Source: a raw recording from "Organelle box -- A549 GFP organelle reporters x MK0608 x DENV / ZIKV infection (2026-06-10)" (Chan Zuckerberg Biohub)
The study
Live human A549 lung adenocarcinoma cells carrying one GFP organelle marker and one mCherry virus reporter are imaged with or without dengue or Zika infection, and with MK-0608 (an inhibitor of viral genome replication) or its solvent DMSO.

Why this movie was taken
It is one field of the uninfected, DMSO control (well 02), to compare with MK-0608 and Zika-infected wells. Fields of one well may overlap. Top left: GFP-G3BP1, a stress granule marker, maximum projection that may not span the whole cell depth. Top right: label-free phase, one plane. Bottom left: mCherry pAL17, a Zika translocation sensor; from general knowledge, such sensors are anchored in the endoplasmic reticulum and move to the nucleus when cut by the viral protease. Its projection is not stated. Bottom right: merge, GFP green, mCherry magenta. Spinning-disk confocal, 0.352 µm per pixel. Four frames, at 0, 6, 12 and 18 h after the first, so events between frames are unseen. Fluorescence has gamma 0.7 and fixed contrast; bright parts can saturate. Bleaching, drift and focus are uncorrected.

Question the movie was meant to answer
Without virus or drug, how are G3BP1 and the sensor distributed, and do they or the cells change over 18 h?

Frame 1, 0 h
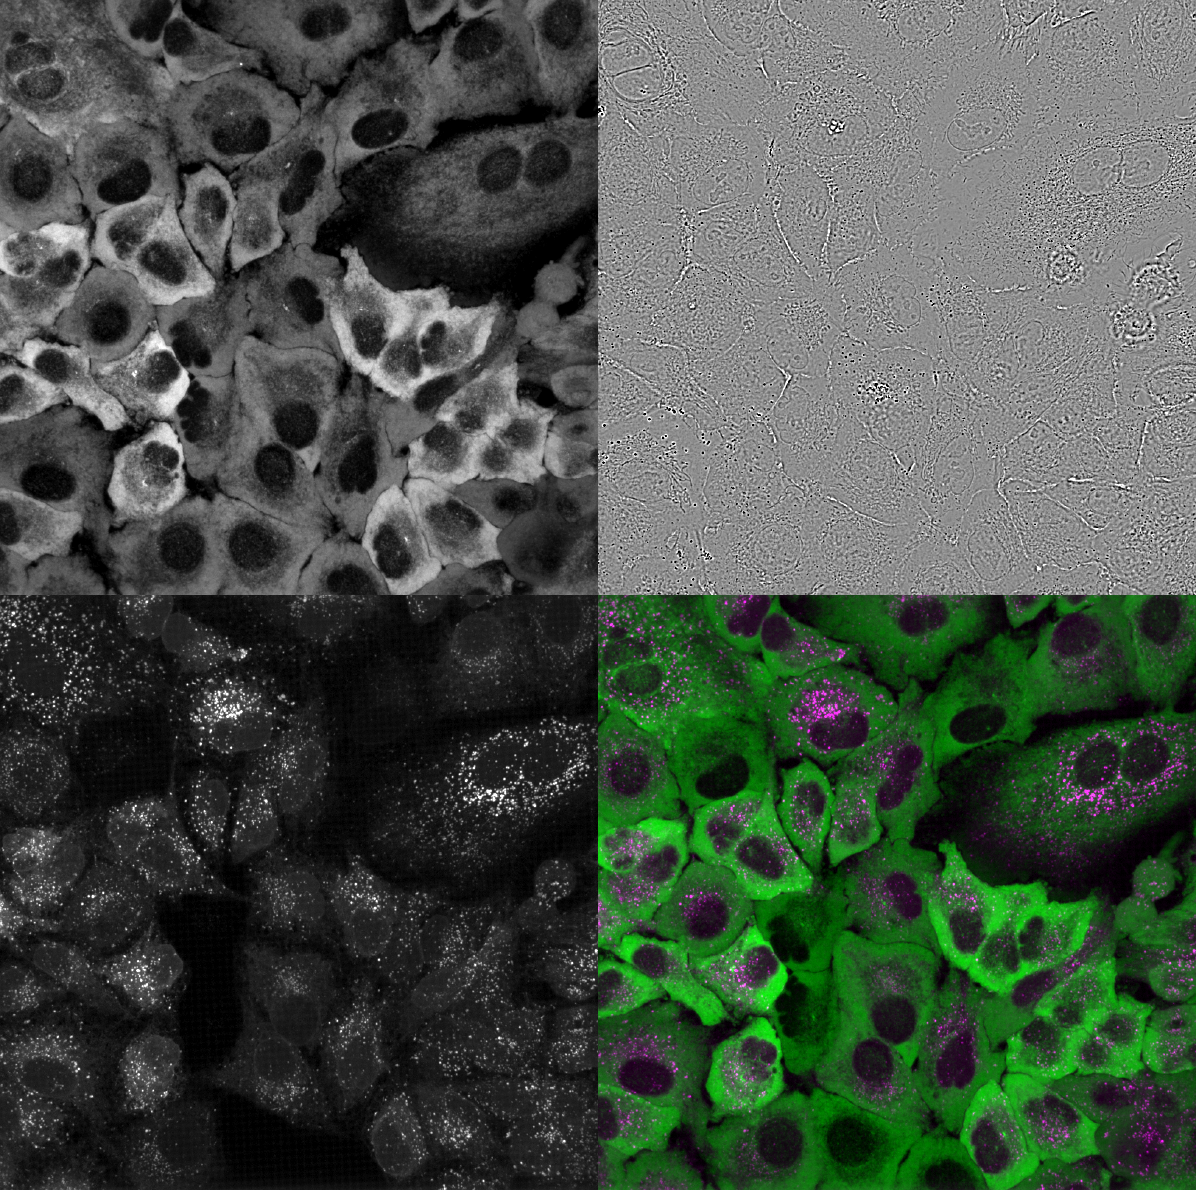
These A549 cells form a nearly confluent epithelial sheet and carry two readouts of viral life. G3BP1 is an RNA-binding protein that normally stays dispersed in the cytoplasm. When stress stalls translation and releases mRNA from ribosomes, it condenses with that RNA into stress granules. The Zika sensor should stay tethered to the ER until viral protease frees its mCherry to enter the nucleus. With neither virus nor MK-0608, this well shows the resting behaviour of both.

The cells look largely unstressed: G3BP1 fills the cytoplasm smoothly and is largely excluded from nuclei. Only a few cells hold one or two small bright specks, too sparse for a typical stress granule response. G3BP1 level differs severalfold between neighbours, probably reflecting uneven reporter expression.

The sensor is not concentrated in nuclei, as expected without protease: haze over nuclei is about as strong as in the cytoplasm around them. A dim haze fills most cells and outlines some nuclei, consistent with sensor in the ER and nuclear envelope. Its brightest signal is in puncta, often clustered beside the nucleus. These may be lysosomes, where acid-resistant mCherry persists, or aggregates; no marker here decides. A few G3BP1-positive cells have almost no sensor, so they could not report cleavage.

Several nuclei are lobed, and at least two giant spread cells have two, suggesting past division failure or fusion. Beside one giant cell, two touching rounded bodies have similar G3BP1 levels and no G3BP1-free nucleus. They could be a dividing pair, since G3BP1 can fill a cell once the nuclear envelope breaks down, or dying cells.

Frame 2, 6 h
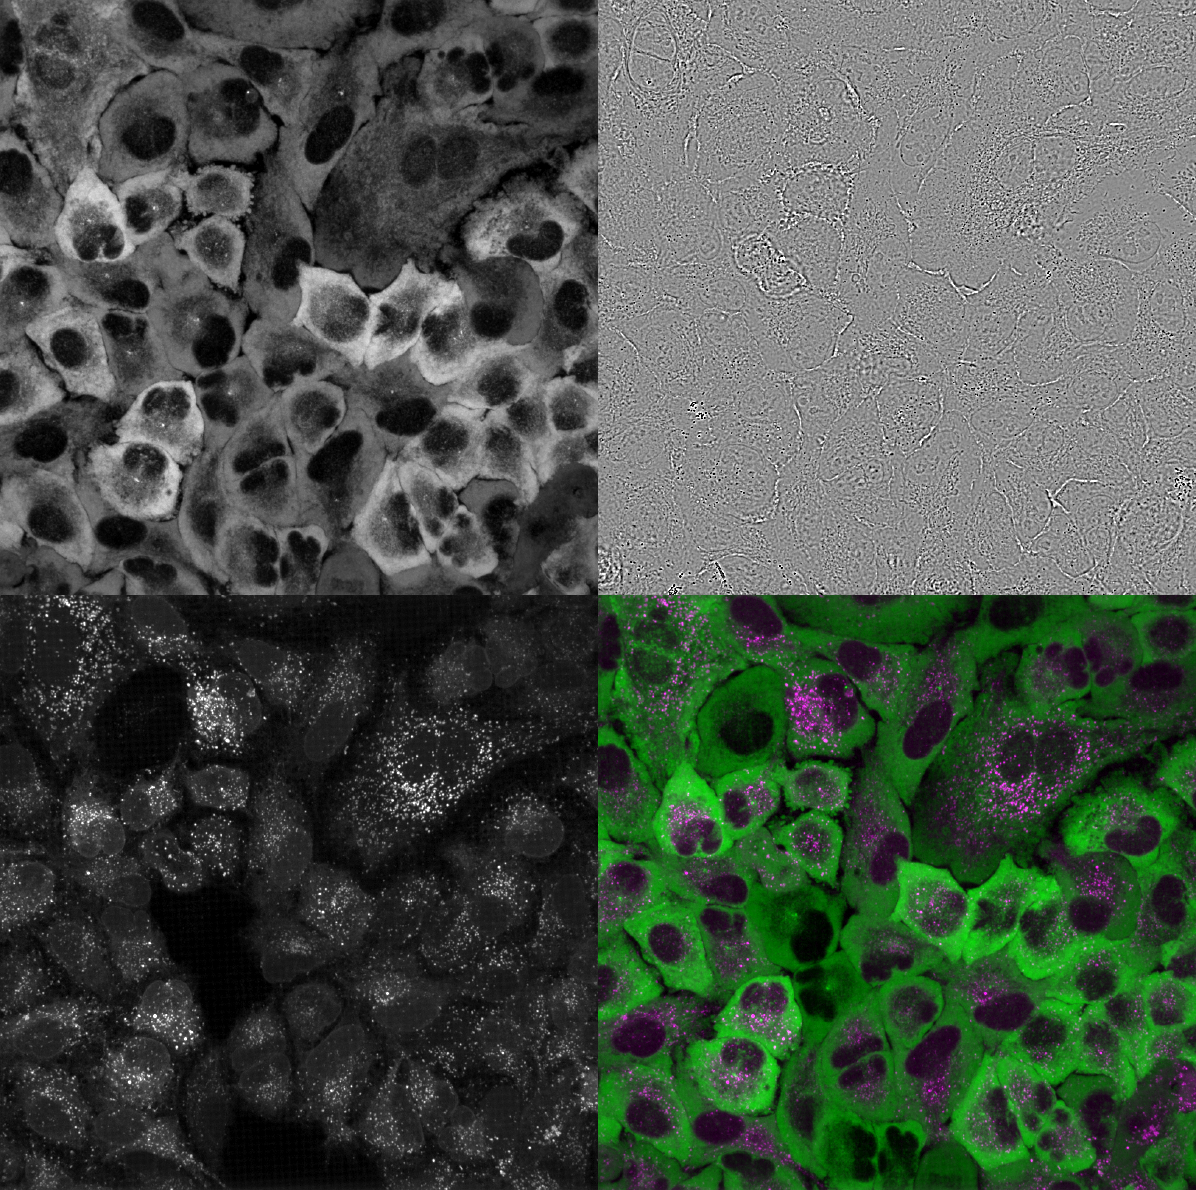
The sheet stays unstressed while its cells divide, move and repack. Two divisions are caught. In one rounded, refractile cell, a waist pinches the body into two lobes; the sensor puncta surround two dark cores that G3BP1 is not excluded from, as expected of separated chromosomes without a sealed envelope. It is probably in late anaphase or cytokinesis. At the sheet's lower edge, a nearly sensor-free cell has lost its nuclear outline and holds a short dark bar in smooth G3BP1, probably a metaphase plate.

The binucleate giant cell's thin margin already spanned part of the gap beside it. That margin has now thickened and adjoining cells have moved in, cutting the bare area by at least two thirds, probably by spreading and crawling. The rounded bodies seen there are gone; they may have detached or respread. Next to the pinching cell, two small cells have rough, blebbed edges where two narrow cells stood before. They may be retracting from neighbours or respreading.

G3BP1 remains mostly smooth and cytoplasmic, with only occasional single specks. One cell beside the giant cell has G3BP1 pitted by dark spots, probably excluding organelles, without the granules of a stress response. The sensor stays punctate, often beside nuclei, and is no more concentrated in nuclei than before, so nothing suggests protease cleavage. Sensor-poor cells persist, consistent with stable differences in reporter expression.

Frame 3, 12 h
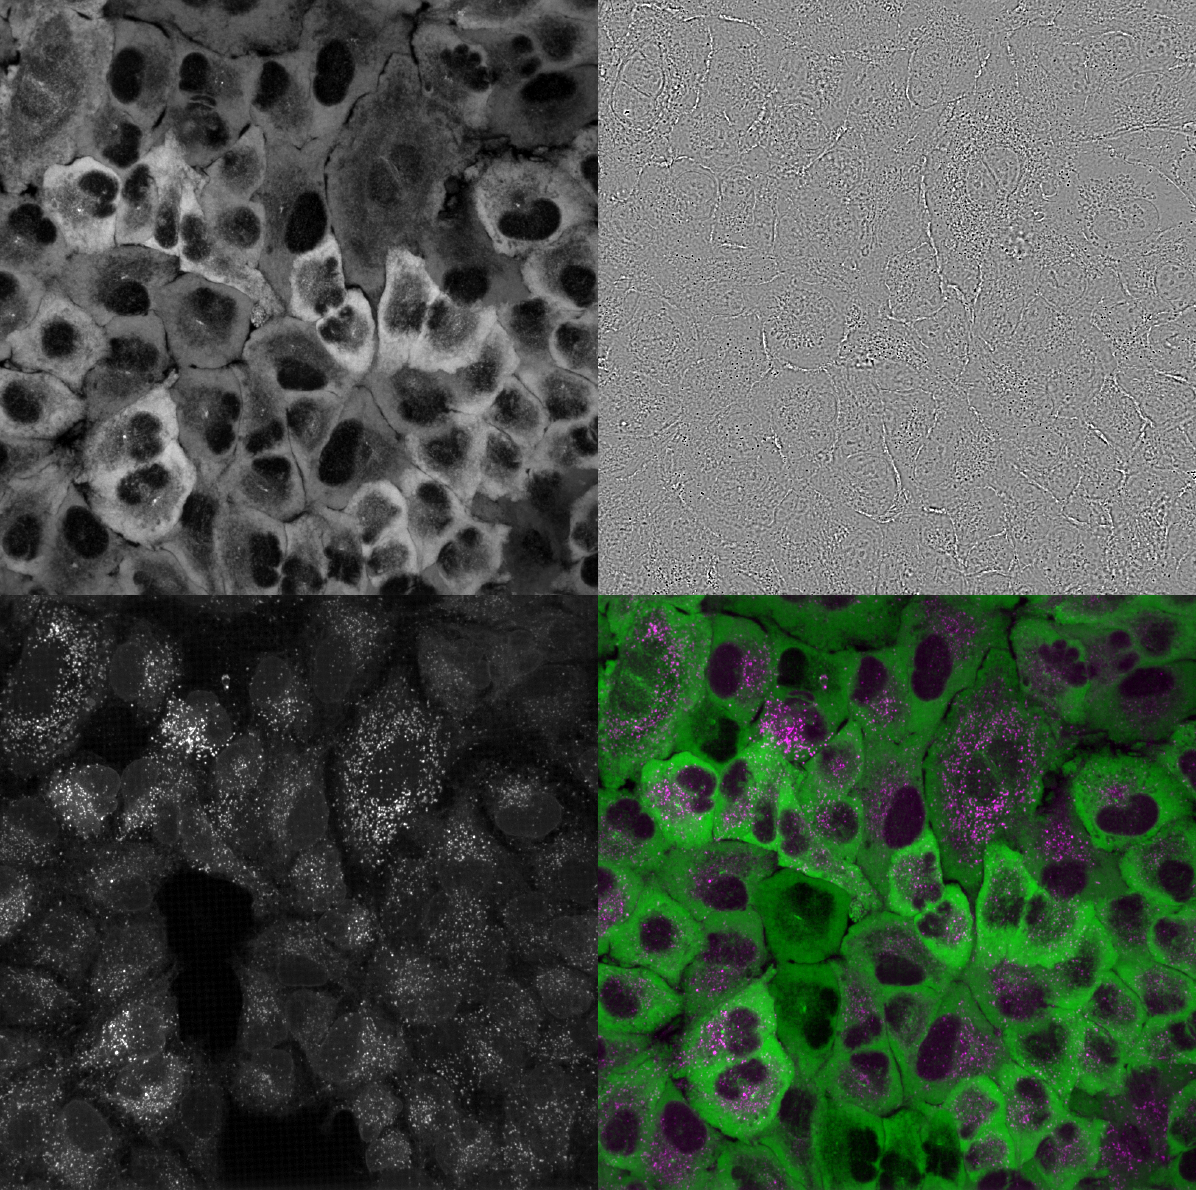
The sheet keeps rearranging without a stress response. The giant cell has narrowed as neighbours press in, and what is left of the gap beside it is a jagged seam with about as little bare area as at 6 h. Phase still shows the giant cell's two nuclei as distinct and pressed flat together, with a G3BP1 streak in the cleft between them. The rough-edged cell across the gap has spread and smoothed.

The pinched cell is no longer rounded, and its daughters cannot be picked out with certainty among the spread cells in its place. The blebbed cells there are no longer recognisable; elongated cells, one with a long tail and granular tip, suggest respreading and crawling rather than death. The metaphase plate is also gone, and the sensor-free cells at the lower edge now have interphase nuclei, so that cell probably completed division, unless it moved out of view.

Below the giant cell, two small, bright, touching cells now lie where one larger cell was. Their matching G3BP1 levels suggest sisters from an unseen division, although migration could also have brought them together.

G3BP1 stays diffuse. Occasional specks persist, and fine streaks over or beside several nuclei look more like cytoplasm in nuclear clefts or folds than stress granules. The sensor remains punctate with no clear nuclear gain, and the sensor-free cells persist.

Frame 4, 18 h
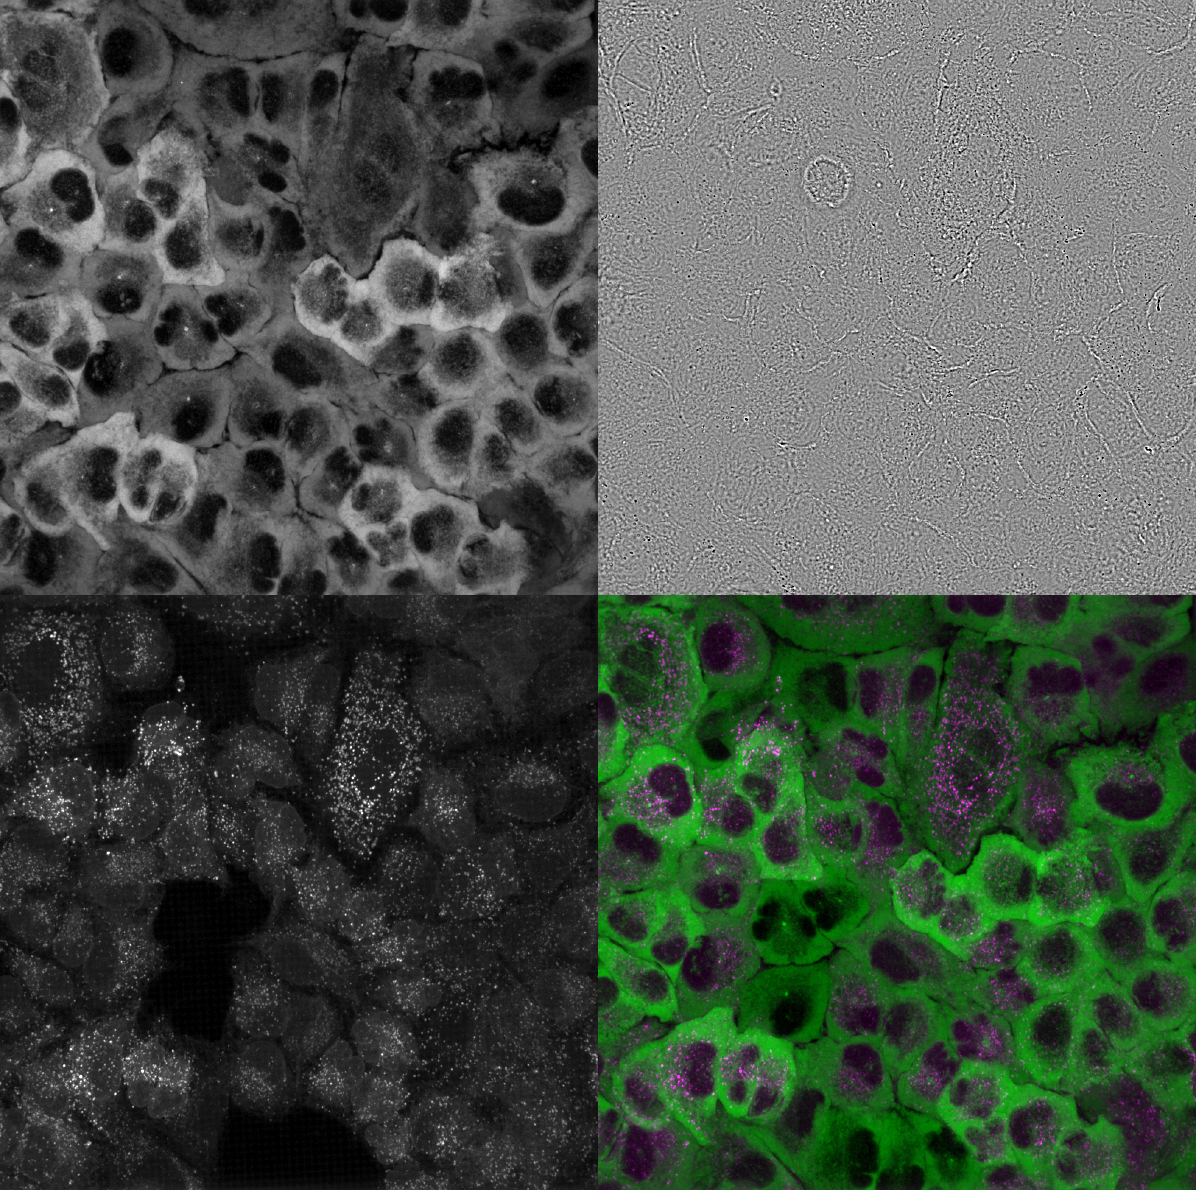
The sheet is packing tighter, with no sign of stress or protease activity. The giant cell has narrowed to a taper, probably squeezed by neighbours, and its sensor puncta are now crowded. The possible sisters below it are still touching. The elongated, granular-tipped cell is no longer recognisable, and compact cells occupy its place, consistent with tail retraction.

In mid-sheet, the upper of two sensor-free cells now appears as two adjoining sensor-free cells, with a border between them in phase; one of them holds separate nuclear profiles. Because such cells are uncommon, division passing on the sensor-negative state is the likeliest explanation, though this division itself was not caught. One refractile, rounded body in phase coincides with a smooth G3BP1 disc about 14 µm across that has no G3BP1-free nucleus and holds a few sensor puncta. It is probably a cell in mitosis, its nuclear envelope gone, although no chromosome plate is clear and a dying cell above the sheet remains possible.

G3BP1 stays smooth and cytoplasmic. Several cells still hold one speck beside the nucleus or in its notch, perhaps near the centrosome, but not the many granules of a stress response. The sensor remains punctate, and haze over nuclei still matches the cytoplasm around them, so these sampled times give a stable baseline despite moving, dividing cells.

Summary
G3BP1 disperses through resting cytoplasm and condenses with mRNA released from ribosomes under stress (PMC10824102). The ER-tethered sensor should release mCherry to nuclei only when viral protease cuts it, as in a similar reporter (PMC9640912). Without virus or MK-0608, these A549 cells showed neither response at 0, 6, 12 or 18 h, while the epithelial sheet changed considerably.

At 0 h, a binucleate giant cell bordered a gap that its thin margin already partly spanned. By 6 h, most of the bare area was covered and nearby rounded bodies were gone. Two cells were caught dividing: one pinched into two lobes, the other probably in metaphase. By 12 h, the giant cell had narrowed and a jagged seam remained of the gap; at 18 h it was tapered among tightly packed neighbours. At 18 h, another rounded cell was probably mitotic, and one sensor-free cell had become two adjoining ones, probably daughters. Crowding therefore reflects proliferation as well as crawling.

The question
Largely answered. All four frames show G3BP1 mostly smooth and cytoplasmic, with severalfold differences between cells and a steady few bright specks, so there is no widespread stress granule response. The sensor stays in cytoplasmic puncta over a dim haze. Haze over nuclei, measured approximately, was 0.95 to 1.0 times that in the surrounding cytoplasm at every time. In two Zika-infected DMSO fields of this experiment, that ratio rose from near 1 to above 2 and bright G3BP1 specks rose about tenfold, so both reporters can respond. Cells themselves change: they divide, the sheet crowds and its gap closes, mostly between 0 and 6 h.

The sampling could miss stress granules that form and dissolve within six hours. Bleaching or a slight loss of sharpness could hide small changes. The infected fields show that the sensor can report infection, but its ER location has no marker here, and sensor-free cells cannot report it.

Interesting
1. The sensor's brightest signal is punctate, over a dim haze with some nuclear rims that suggests an ER pool. The puncta may be lysosomes, where cleaved red fluorescent tags can accumulate (PMC10085801), or aggregates; lysosomes seem likelier, with moderate confidence. LAMP1 or LysoTracker and an ER marker, plus antibody to the sensor's other end, would distinguish intact from degraded protein.

2. The giant cell's nuclei stand out from the cytoplasm less clearly at 12 and 18 h than at 0 h. Their G3BP1 signal does not rise; the cytoplasm around them dims by about a quarter. G3BP1 entry into these nuclei is therefore not supported, and the change probably comes from the cell's altered shape and the projection. Single z-planes with a nuclear stain would test this.

3. Several cells, from 0 h onward, hold one G3BP1 speck beside the nucleus or in its notch. It could be a centrosome-associated deposit, a small condensate or a reporter aggregate. The position is fairly clear, the identity unknown. Pericentrin and poly(A) RNA staining, and cycloheximide, which dissolves stress granules, would separate these; endogenous G3BP1 staining in parental cells would test for a tag artefact.

